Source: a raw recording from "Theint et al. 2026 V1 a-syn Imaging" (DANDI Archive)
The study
Lewy body dementias involve alpha-synuclein aggregates in cortical neurons and impaired visual perception. The authors injected primary visual cortex (V1) of Thy1-jRGECO1a mice with alpha-synuclein pre-formed fibrils, which seed aggregates, or a control solution, and imaged the mice awake through a cranial window over the following months.

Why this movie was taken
It is one of many recordings of spontaneous or grating-evoked activity. Mouse 306, awake and head-fixed, faces a black screen 3 months after injection; no stimulus is given, and the file does not say which injection it received. Two-photon imaging, upper layers of V1. jRGECO1a brightens when neurons and their processes fire; it does not report aggregates. Left: fluorescence. Right: dF/F against each pixel's 30th percentile in this clip, 0% black to +74% white; faint flickering grain is photon noise. Pixels 1.1 µm. The clip is 59.6 s from a longer recording (raw frames 2235-2834 of 3000, 10 Hz), 4 raw frames averaged per frame (0.4 s), so fast events are blurred. Frames were rigidly aligned; motion in depth and bleaching are uncorrected. The view may be rotated or mirrored.

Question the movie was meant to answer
Which neurons are active without visual stimulation, how often, and how is their activity arranged in space and time?

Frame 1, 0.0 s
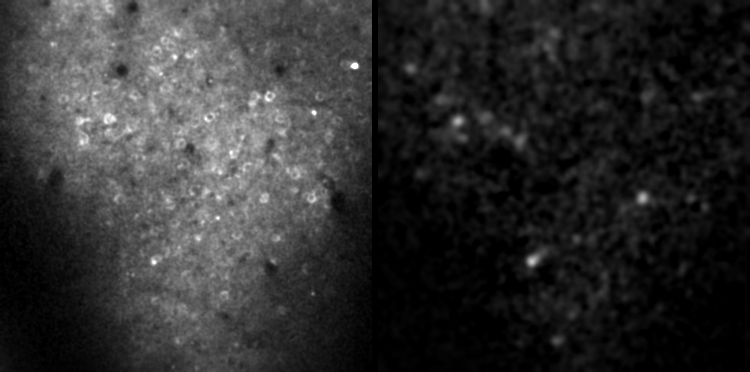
This is a patch of upper-layer V1 in an awake mouse, where excitatory pyramidal neurons sit in a dense felt of dendrites and axons. Thy1 drives jRGECO1a mainly in pyramidal cells. Spikes open voltage-gated calcium channels, calcium binds the sensor, and fluorescence rises quickly. After visual responses in V1 of Thy1-jRGECO1a lines it halves in about 0.11-0.18 s (PMC6181368). Each 0.4 s frame therefore reports very recent firing rather than single spikes, and a signal that holds over several frames probably means continued firing. Many somata appear as rings because the sensor is largely kept out of the nucleus; the haze between them is neuropil, and the dark round gaps are probably blood vessels. A few compact, solidly bright bodies could be sensor-filled cells, sensor accumulated in lysosomes as known in these mice (PMC6181368), or autofluorescent material, so brightness alone does not mean activity.

With only a black screen, firing must come from recurrent cortical circuits, ongoing thalamic input and behavioural state. The recording asks which cells join in, how often, and whether together. Seeded alpha-synuclein could alter this, but this mouse's injection is unknown.

At this moment activity is sparse. A compact body in the lower part of the tissue is elevated, with a short extension that may be a dendrite or a neighbour. A ring-shaped soma across the field is also raised, and a loose group on the opposite side is weaker. Most other somata, though visible, are near baseline, and the neuropil shows no broad rise.

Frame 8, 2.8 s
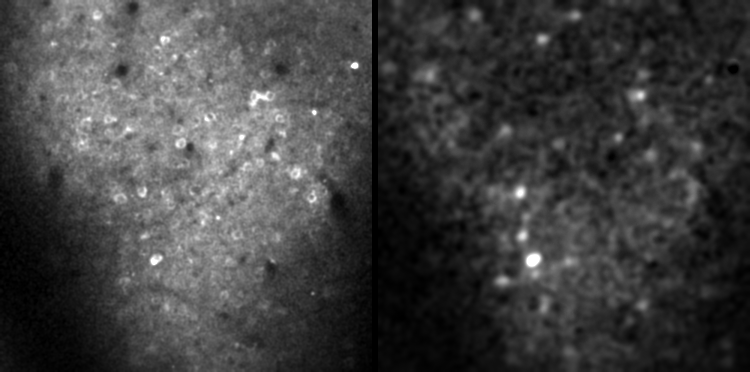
The local network produces two bursts separated by near silence. The cells active at the start fade within about 0.8 s. At 1.2 s the compact lower cell then fires strongly, near +90%, with a small neighbour and a few scattered somata, while neuropil rises about 9%. Two adjacent neurons above it brighten in turn, at 0.8 and 1.6 s, and by 2.0 s almost nothing is above baseline.

Between 2.4 and 2.8 s many scattered somata rise within one 0.4 s frame, and neuropil climbs to about 17% above baseline. That near-synchrony suggests common drive, probably recurrent excitation, thalamic input or an arousal change, since nothing was shown. The neuropil rise would reflect many active axons and dendrites, some belonging to cells outside this plane.

The compact body responds about as strongly as at 1.2 s, now looking larger and ring-like, so it is probably an active neuron rather than autofluorescent material. By contrast, the brightest solid body near the edge does not join in, which argues against a simple overall brightness change. Resting rings and landmark bodies stay in place through the burst, so a depth shift is unlikely to explain it.

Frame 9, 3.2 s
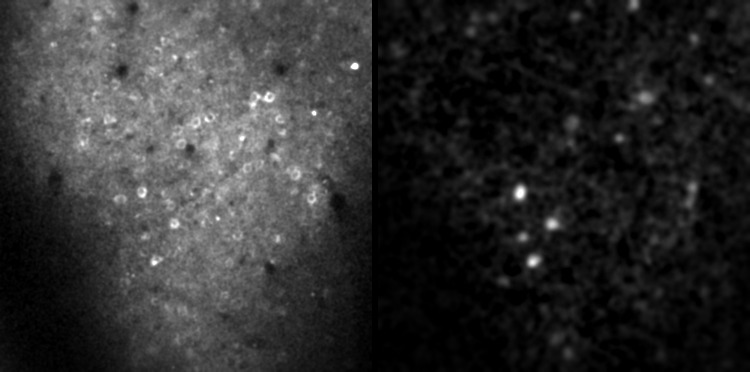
The shared burst ends almost as abruptly as it began, leaving a few neurons active. Within 0.4 s the neuropil falls from about 17% to 5% above baseline and most of the scattered somata quieten, so the common input was probably brief.

In the lower cluster, the compact cell dims but stays well elevated, as its small neighbour fades further. The ring-shaped neuron above them strengthens slightly, which means continued spiking there, because calcium clearance alone should have dimmed it sharply. A nearby soma that was silent during the burst now brightens, and another ring-shaped cell farther up rises weakly. These neurons may be recruited late by local excitation, or may fire independently.

A collapse this fast is within the sensor's kinetics when many axons and dendrites stop firing together. Resting rings and vessels keep their positions across the step, so the synchrony looks neural rather than a product of movement.

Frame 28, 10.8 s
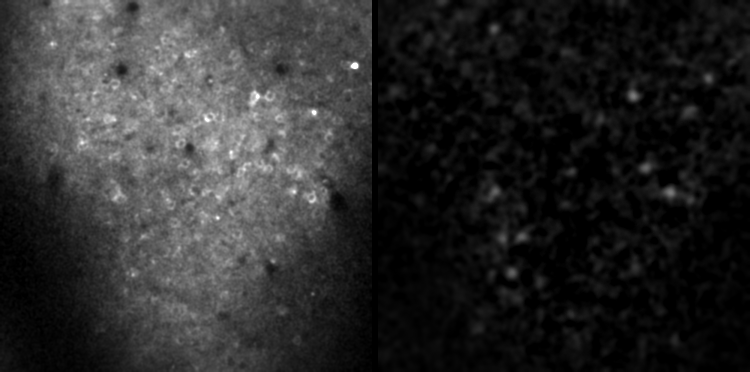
The network passes through a second group event with a largely different cast, then keeps fluctuating, with weaker shared rises and isolated firing. At 3.6 s neuropil rebounds by about 8% with a few lower cells, and by 4.4 s the lower cluster is almost silent. At 5.6 s a soma just beside the earlier ring-shaped neuron gives the strongest signal, more than doubling, while that neuron is only faintly raised. Several scattered somata and a close pair are also up, with neuropil about 7% above baseline. The lower cluster does not rejoin.

Such selective recruitment suggests that shared drive pushes different subsets of pyramidal cells past threshold, probably through local connections and each cell's recent state. It is harder to explain by a depth shift, since many neighbouring somata barely change. The strong response fades by about half at 6.0 s and is gone by 7.2 s, as expected when firing tapers and stops.

A lower group that includes the compact cell fires with a modest neuropil rise at 7.6-8.0 s. One upper soma flashes strongly at 8.8 s, and at 10.0 s neuropil rises about 10% across much of the patch with few bright somata. That last rise is probably activity in axons and dendrites, many from cells outside this plane. By 10.8 s only scattered cells are weakly up.

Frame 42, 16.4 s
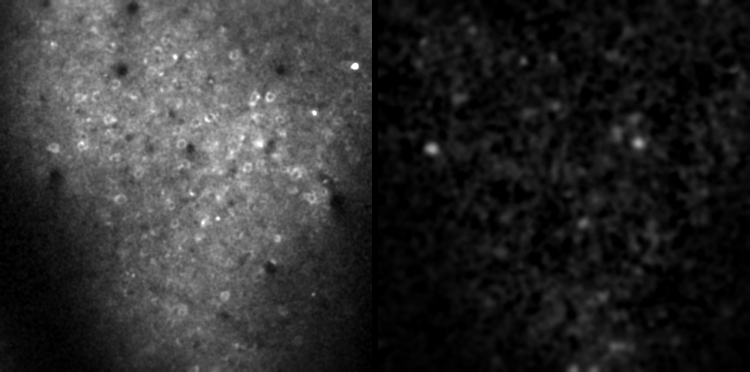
The network goes through a broad but weak neuropil rise, a quiet spell and then a third group event, again with its own cast. At 11.2 s neuropil is about 10% up with few bright somata; at 11.6 s it has fallen while a small knot of neighbouring neurons fires with a few scattered cells. From 12.4 to 14.0 s these have faded and the neuropil sits at or slightly below baseline, as expected if shared synaptic input lapses.

Activity returns at 14.4 s, when the compact lower cell brightens again. By 14.8 s it fires strongly and neuropil is about 9% up, peaking near 11% at 15.2 s. By 15.6 s three adjacent lower somata dominate. Their closeness suggests shared local input, probably recurrent, but does not prove they are connected.

By 16.4 s that trio has mostly faded, with one cell weakly raised. A soma near the tissue's dim margin, already active at 15.6 s, has strengthened, and one beside a dark gap is raised. These opposite trends fit a common rise in drive that is turned into spikes at different times in different cells.

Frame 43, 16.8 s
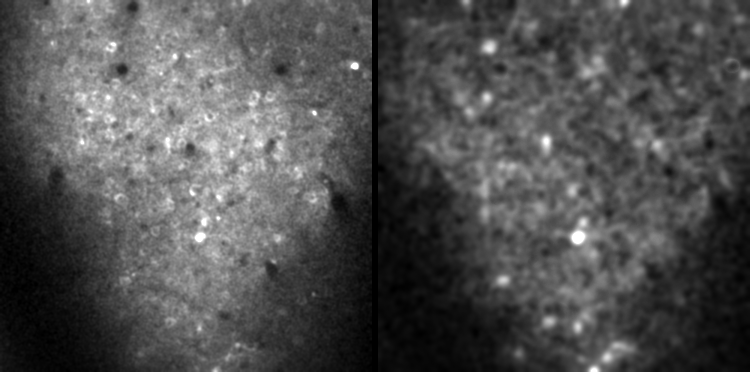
V1 enters the strongest shared rise so far while the brain also begins to move. Neuropil jumps from about 3% to 28% above baseline within one 0.4 s frame, across almost the whole patch. The main vessels and constant bright bodies stay in place, so a broad burst of axonal and dendritic activity is the more likely main cause.

A change in depth accompanies it. Ring-shaped somata that were distinct at 16.4 s, including the strong cell near the dim margin and two in the lower tissue, vanish or nearly vanish from the raw fluorescence. Falling calcium dims a neuron but should not erase its resting ring this quickly, so a slightly different layer of cells is probably in view. Which individual somata joined is therefore less certain than the rise itself.

The largest response is a solid, round body in the lower tissue. It sits where one of the trio fired at 15.2-15.6 s, so it is probably that neuron firing again, with focus possibly adding to it. Running or arousal could produce both the movement and the excitation, but behaviour is not shown.

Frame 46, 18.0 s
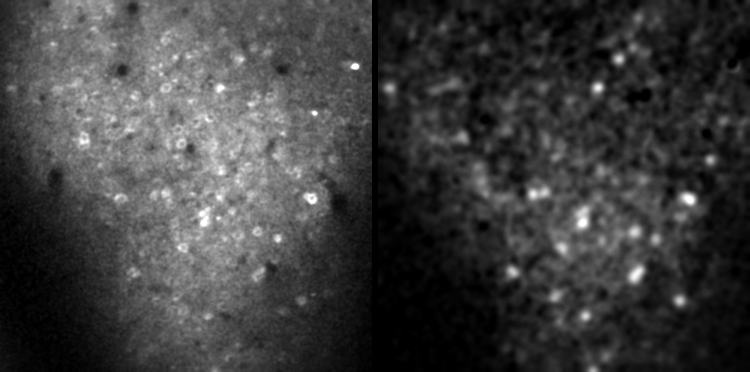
The shared rise peaks and begins to subside while the brain is displaced, so both activity and a shifted view shape this spell. Neuropil reaches about 31% at 17.2 s and is still about 15% up at 18.0 s. The edge body splits or smears at 17.2-17.6 s and some landmark rings are missing, which marks the largest displacement so far; the original view is only partly restored by 18.0 s.

The solid body that dominated at 16.8 s weakens strongly by 17.2 s. The sensor clears fast enough for a burst to end within one frame, although the shift may have helped.

The close pair in the lower tissue, one of which was in the 15.6 s trio, stays strong throughout, pointing to sustained firing. A soma beside the large dark gap near the tissue's side brightens at 17.6 s and stays raised at 18.0 s while keeping its ring, one of the better candidates for real spiking here. Two lower somata peak with it, then weaken. Another soma, on the opposite side, turns solid at 17.6 s and is a ring at 18.0 s; the same cell fired at 5.2 s, so a burst is plausible, but focus may contribute. An arousal change could underlie both the movement and the firing; in other work arousal depolarizes V1 at first (PMC5883328).

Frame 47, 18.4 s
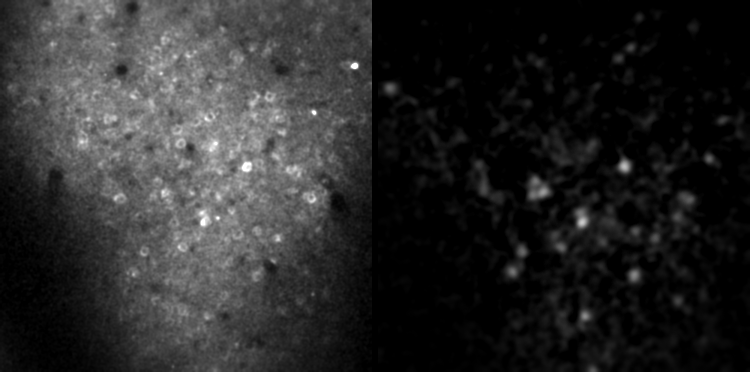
The group event winds down as the brain returns close to its earlier depth. Neuropil drops from about 15% above baseline to baseline within 0.4 s and most responding somata weaken, as expected if shared drive lapses. Ring-shaped cells that belonged to the earlier view sharpen again, so part of the change in visible somata is the view settling back.

A solid, very bright soma dominates the central tissue. A resting ring lay at this place at 16.4 s, before the displacement, so this is probably that neuron firing a burst rather than a new cell entering focus.

The close pair in the lower tissue still holds most of its signal as its surroundings darken, which suggests it has not yet stopped firing. The soma beside the large dark gap keeps its ring but loses most of its response, so firing there has probably slowed or stopped. To one side, two neighbouring active profiles become a cluster of three, suggesting either late local recruitment or a neighbour exposed by the returning view.

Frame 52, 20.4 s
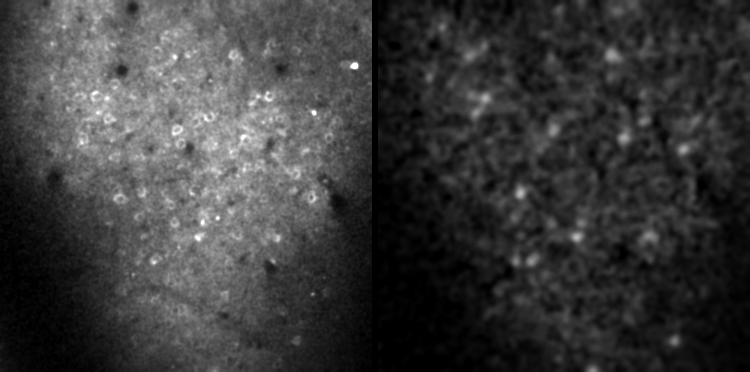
V1 falls into a deep lull lasting over a second, then a new group rise sweeps the tissue. From 18.8 to 19.6 s neuropil is about 14% below baseline and nearly every soma is quiet, the deepest low so far. Resting rings and vessels are back in their usual places, so this is best read as a withdrawal of shared synaptic drive, and it shows that the usual baseline itself contains ongoing activity. Arousal in V1 can bring depolarization followed by hyperpolarization (PMC5883328), which would fit a lull right after the large rise, but behaviour is unseen. The bright central soma falls to barely raised in one step while its ring stays in place, as a burst that stopped would do with this fast sensor.

Activity returns in stages: a few cells in one upper corner at 19.6 s, then two lower neurons at 20.0 s, one of them still strong now. Between 20.0 and 20.4 s the neuropil rises almost everywhere, to about 13% above baseline, and scattered somata join. Most ring-shaped cells stay sharp and in place through this step, making real, widespread excitation likely, though slight movement may add to its near-uniformity.

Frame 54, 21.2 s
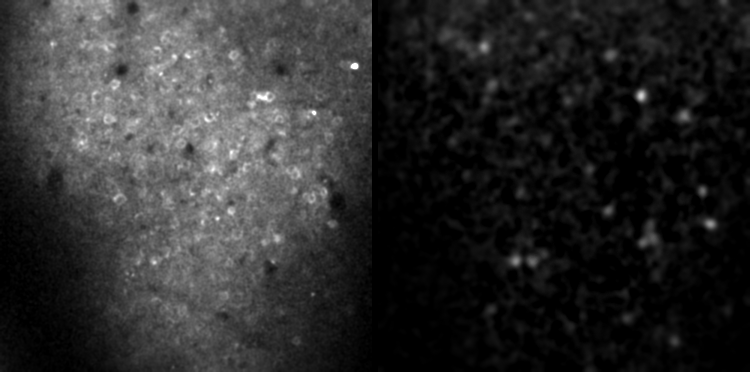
The group rise subsides over about 0.8 s, leaving a few neurons as the main sources of signal. The neuropil is slightly lower at 20.8 s and near baseline by 21.2 s, consistent with fading shared drive. Most resting rings and the constant bright bodies stay in place, so the decay is probably mainly neural.

The clearest candidate for spiking is a small profile wedged between the upper pair of rings, which becomes by far the strongest responder at 20.8 s and is still nearly as strong at 21.2 s. It also brightened in the 2.8 s burst. The rings beside it stay recognisable throughout, making a passing focus change less likely, and calcium clearance would have dimmed it much more in 0.4 s, so it probably keeps firing.

A soma just below the large dark gap at the tissue's side rises from weak to clear as the neuropil falls, and may be recruited late. The close pair in the lower tissue dips, then strengthens, probably by renewed firing.

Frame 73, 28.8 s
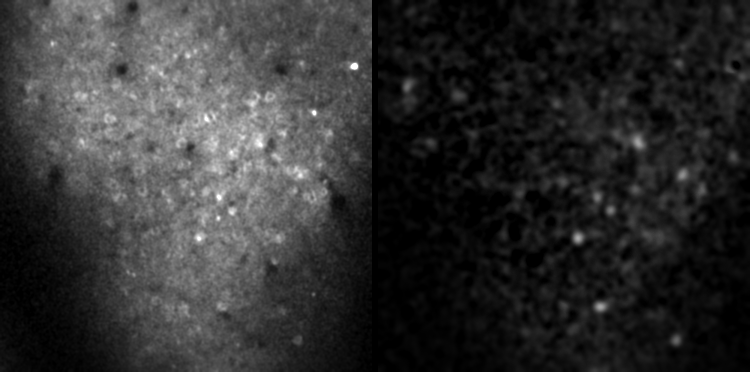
V1 goes through another selective group event, then a lull, then partial reactivation. By 22.4 s the strong responder from 20.8 s is back to baseline while its ring-shaped neighbours stay visible, so it has stopped firing. One soma beside the large dark gap at the tissue's side fires from 22.8 s onward and leads at 23.6 s, when many scattered somata are up with only modest neuropil signal, about 5%. Its ring is recognisable before, during and after, so real, sustained firing is likely. The low neuropil suggests selective recruitment rather than strong common drive.

Most of this is gone by 24.8 s, with a close pair elsewhere still raised, and at 26.8-27.2 s the network is nearly silent, with neuropil about 7% below baseline. A lower group is active at 27.6 s; one of its members persists at 28.8 s, when the neuropil rises unevenly, mainly on one side, and other lower cells join. A soma near the lower margin, strong at 22.4 s, responds again, so some neurons are recruited repeatedly. Upper rings blur at 28.8 s and the constant bright body shows an edge artefact, so movement is probably beginning.

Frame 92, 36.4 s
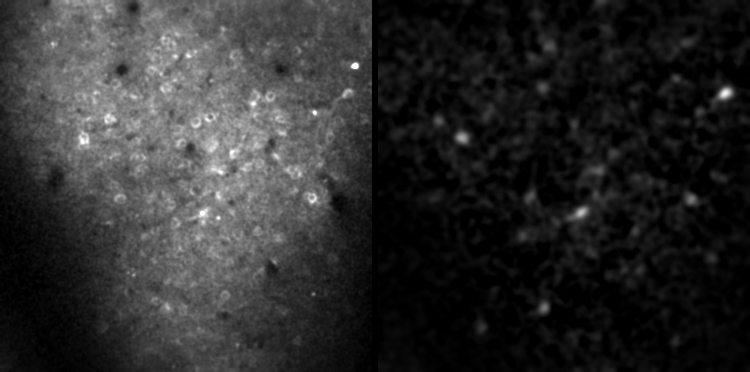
V1 comes through a spell of brain movement, then moves through three modest shared rises with changing casts. From 29.2 to 30.0 s the tissue smears, yet neuropil stays near baseline, so this movement by itself adds little signal. At 30.0 s one lower cell is strong and a near neighbour has joined it; both fade by 31.2 s.

At 31.6 s neuropil is about 9% up, the lower cell fires again and several scattered somata join; by 32.8 s little is active. A second rise at 33.2-33.6 s brings a soma on one side, one in the lower tissue and one in the upper tissue, which peaks alone at 34.0 s. At 34.8 s a third rise, again about 9%, recruits upper and lower somata together. By 35.2 s neuropil has dropped, but two of its upper somata stay bright and others join, suggesting firing that outlasts common drive. The upper cells are weak by 36.4 s, with rings still recognisable, so they have probably stopped firing rather than left focus.

A ring-shaped soma beside the large dark gap is raised at most times from 34.0 to 36.4 s, suggesting sustained or repeated spiking. Another, on the opposite side, strengthens in place. Two elongated profiles newly seen at 36.4 s, one a soma with a thin process, are probably newly firing.

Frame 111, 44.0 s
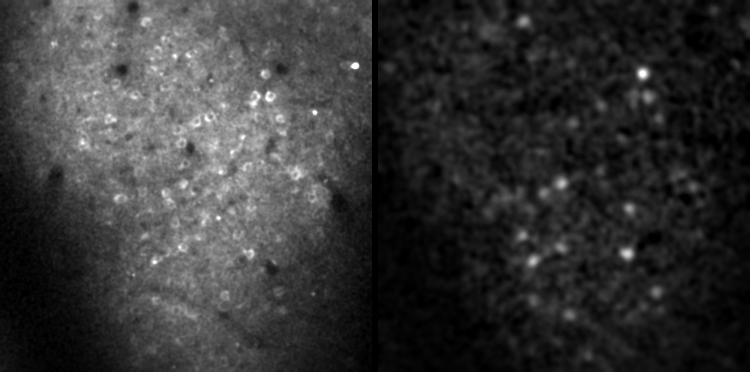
V1 passes from scattered upper firing through a group event, an abrupt lull and then a spell in which lower neurons fire repeatedly. The two elongated profiles from 36.4 s are quiet by 37.6 s, and a different body lights up near the one with the thin process; resting rings hold their places, so this is probably one cell stopping as another starts. At 38.4 s neuropil rises about 11% and many somata join, led by one toward the dim margin. A smaller rise at 39.2 s has a different cast, then everything drops below baseline at 39.6 s, when only a few mostly lower cells remain.

The strongest response comes next from a single neuron: the ring-shaped cell of the lower cluster that fired at 3.2 s roughly doubles its fluorescence at 40.8-41.2 s while neuropil is near baseline. A burst this large without a shared rise suggests strong cell-specific drive.

Neuropil is broadly raised at 41.6 s, then dips below baseline at 42.4 s even as the compact lower cell keeps strengthening, peaking at 43.6 s and still raised at 44.0 s, so it fires for seconds. Two upper rings, recognisable throughout, brighten together at 42.8 s.

At 44.0 s neuropil rises again, about 9%. The strongest soma, just above that pair, was already weakly visible at 43.6 s and brightens in place, so firing is likely.

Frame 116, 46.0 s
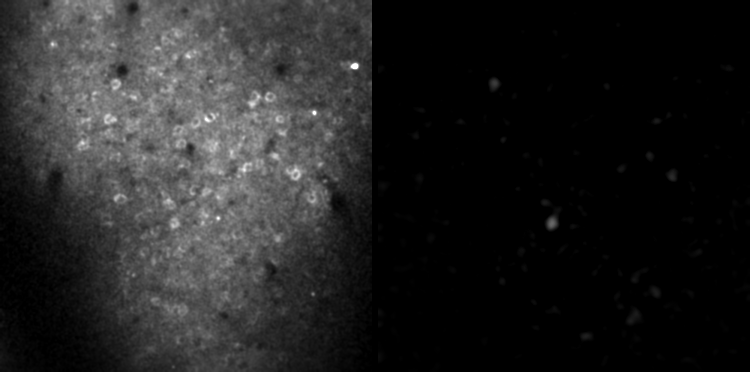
V1's rise at 44.0 s weakens, activity passes through a different set of neurons, and then nearly the whole patch falls to or below baseline. By 44.4 s the soma that led at 44.0 s is down to about a third of its response, leaving a faint profile in the same place; calcium clearance with this fast sensor explains that. Activity rebuilds unevenly: one soma on one side and a small group on the other lead at 44.8 s, then scattered upper cells and the neuropil around them rise at 45.2 s.

At 45.6 s a central-lower soma dominates amid neuropil raised by about 10%. It remains at 46.0 s with roughly half its response and a visible ring, so it probably fires on a little after the others stop.

The final drop takes neuropil from about 10% above to 7% below baseline in one 0.4 s step, steeper than the step into the 18.8 s lull. Resting rings, vessels and constant bright bodies stay put, and the sensor is fast enough to follow it. The likely cause is a near-simultaneous lapse in the firing of many axons and dendrites, as expected if shared drive is withdrawn.

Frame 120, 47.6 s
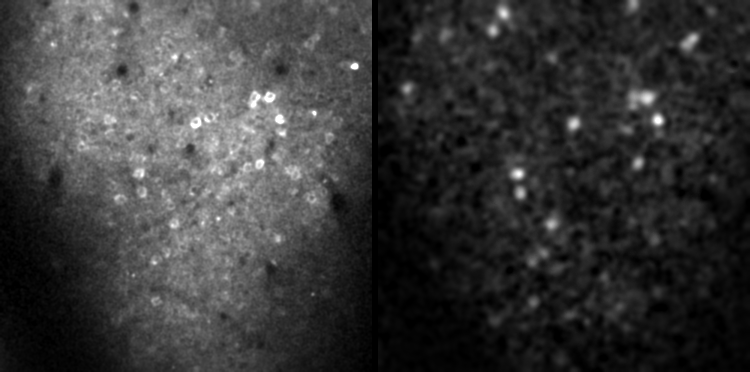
V1 stays almost silent for one more frame, then rebuilds into a group event in which neighbouring neurons lead in turn. At 46.8 s the neuropil rises moderately, with a few lower somata and one member of an upper pair of rings. By 47.2 s that cell has faded while its partner gives a very strong response. The partner's ring is recognisable before and after, so an intense spike burst is likely. At 47.6 s it still keeps most of its response, more than calcium clearance would leave after 0.4 s, so it probably fires on.

At 47.6 s another ring just below the pair fires strongly, and many scattered somata join amid broader neuropil signal, about 11% above baseline. This succession could reflect local recurrent excitation on top of rising shared drive, though it does not prove connection. The central-lower soma from 45.6 s brightens again, suggesting renewed firing.

Two adjacent somata on the opposite side also brighten. Both sites fired earlier, one at 5.6 s and the other at 3.2 and 40.8 s, and resting rings elsewhere hold, so this is probably repeat recruitment rather than a change in depth.

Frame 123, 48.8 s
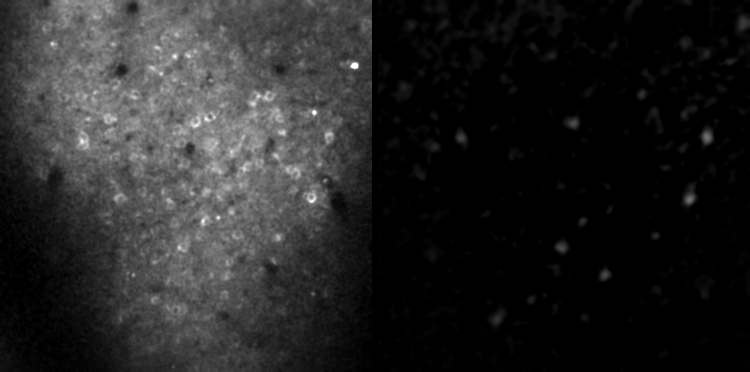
V1's group event winds down over about 0.8 s as activity shifts to other neurons, and then nearly the whole patch drops below baseline. At 48.0 s the neuropil is still broadly raised, but the strongest member of the upper pair has lost most of its response while both rings remain visible, fitting an end to its firing and rapid calcium clearance. A soma farther up flashes at the same time.

By 48.4 s the upper neuropil has quietened while some lower tissue stays active, suggesting that drive lapses unevenly. A ring beside the large dark gap, recognisable throughout, strengthens and remains raised at 48.8 s despite the general drop, so it is probably spiking late. A central ring instead fades steadily in place from 47.6 s. That is slower than clearance alone, so its firing probably tapers.

The last 0.4 s step takes the neuropil from about 3% above to 5% below baseline, a smaller version of the fall at 46.0 s. Rings and vessels again stay in place, so withdrawn synaptic drive is the likely cause. The two adjacent somata on the opposite side have dimmed over the preceding second, as cells that stop firing would.

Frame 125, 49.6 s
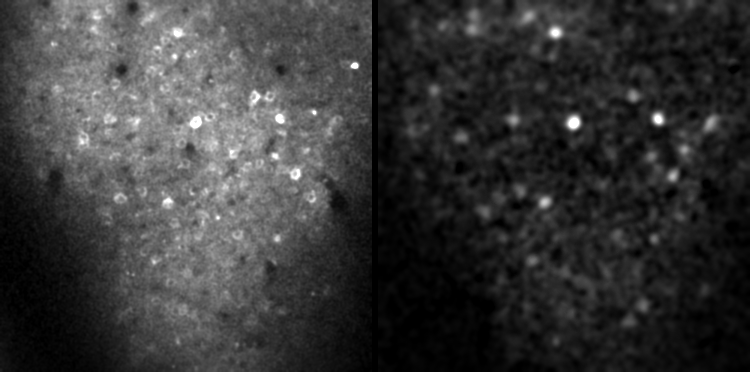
V1 leaves its brief silence and recruits a small, mostly upper set of neurons, each in turn, as neuropil signal returns. The neuropil comes back in one 0.4 s step at 49.2 s, nearly everywhere, and reaches about 10% above baseline at 49.6 s, as restored shared drive would predict.

The clearest case for spiking is one of two adjacent central rings. It was weakly raised at 48.8 s and becomes very bright and nearly solid at 49.2-49.6 s, while its partner stays visible and dim. A focus change would be unlikely to pick out one of the pair so strongly, so this is probably a sustained burst in that cell.

A lower soma and a ring near the large dark gap strengthen by 49.6 s, while another responder fades after 49.2 s. The gap-side ring that was active at 48.8 s loses its response in place, as clearance predicts. Two solid somata newly prominent at 49.6 s, one of them in the upper tissue, lie where neurons fired earlier, at 47.6-48.4 s and near 34 s, so repeat firing is more likely than cells entering focus.

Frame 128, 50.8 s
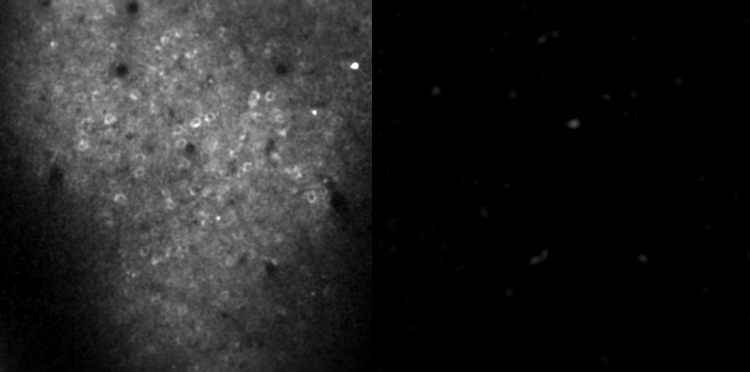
V1's small upper ensemble switches off over about a second, and then almost the whole patch falls below baseline. The central neuron holds nearly its full response from 49.2 through 50.4 s, when its ring shows again, and is only weakly raised at 50.8 s, while its dim partner remains in view throughout. The sensor halves in a fraction of a second, so a plateau this long means continued firing that then stops. One of the two solid somata from 49.6 s turns into a fading ring, so it was probably firing; the upper one stays bright at 50.0 s and weakens in the same place, which suggests the same.

As these decline, the compact lower cell and its close neighbour, the pair already active at the start of the clip, rise at 50.0 s and remain faintly raised after the drop, as does an upper soma on one side.

The neuropil thins by 50.4 s, then collapses in one step to about 9% below baseline, the third such fall in five seconds. Resting rings keep their places each time, so repeated lapses in shared drive are more plausible than repeated movement in depth.

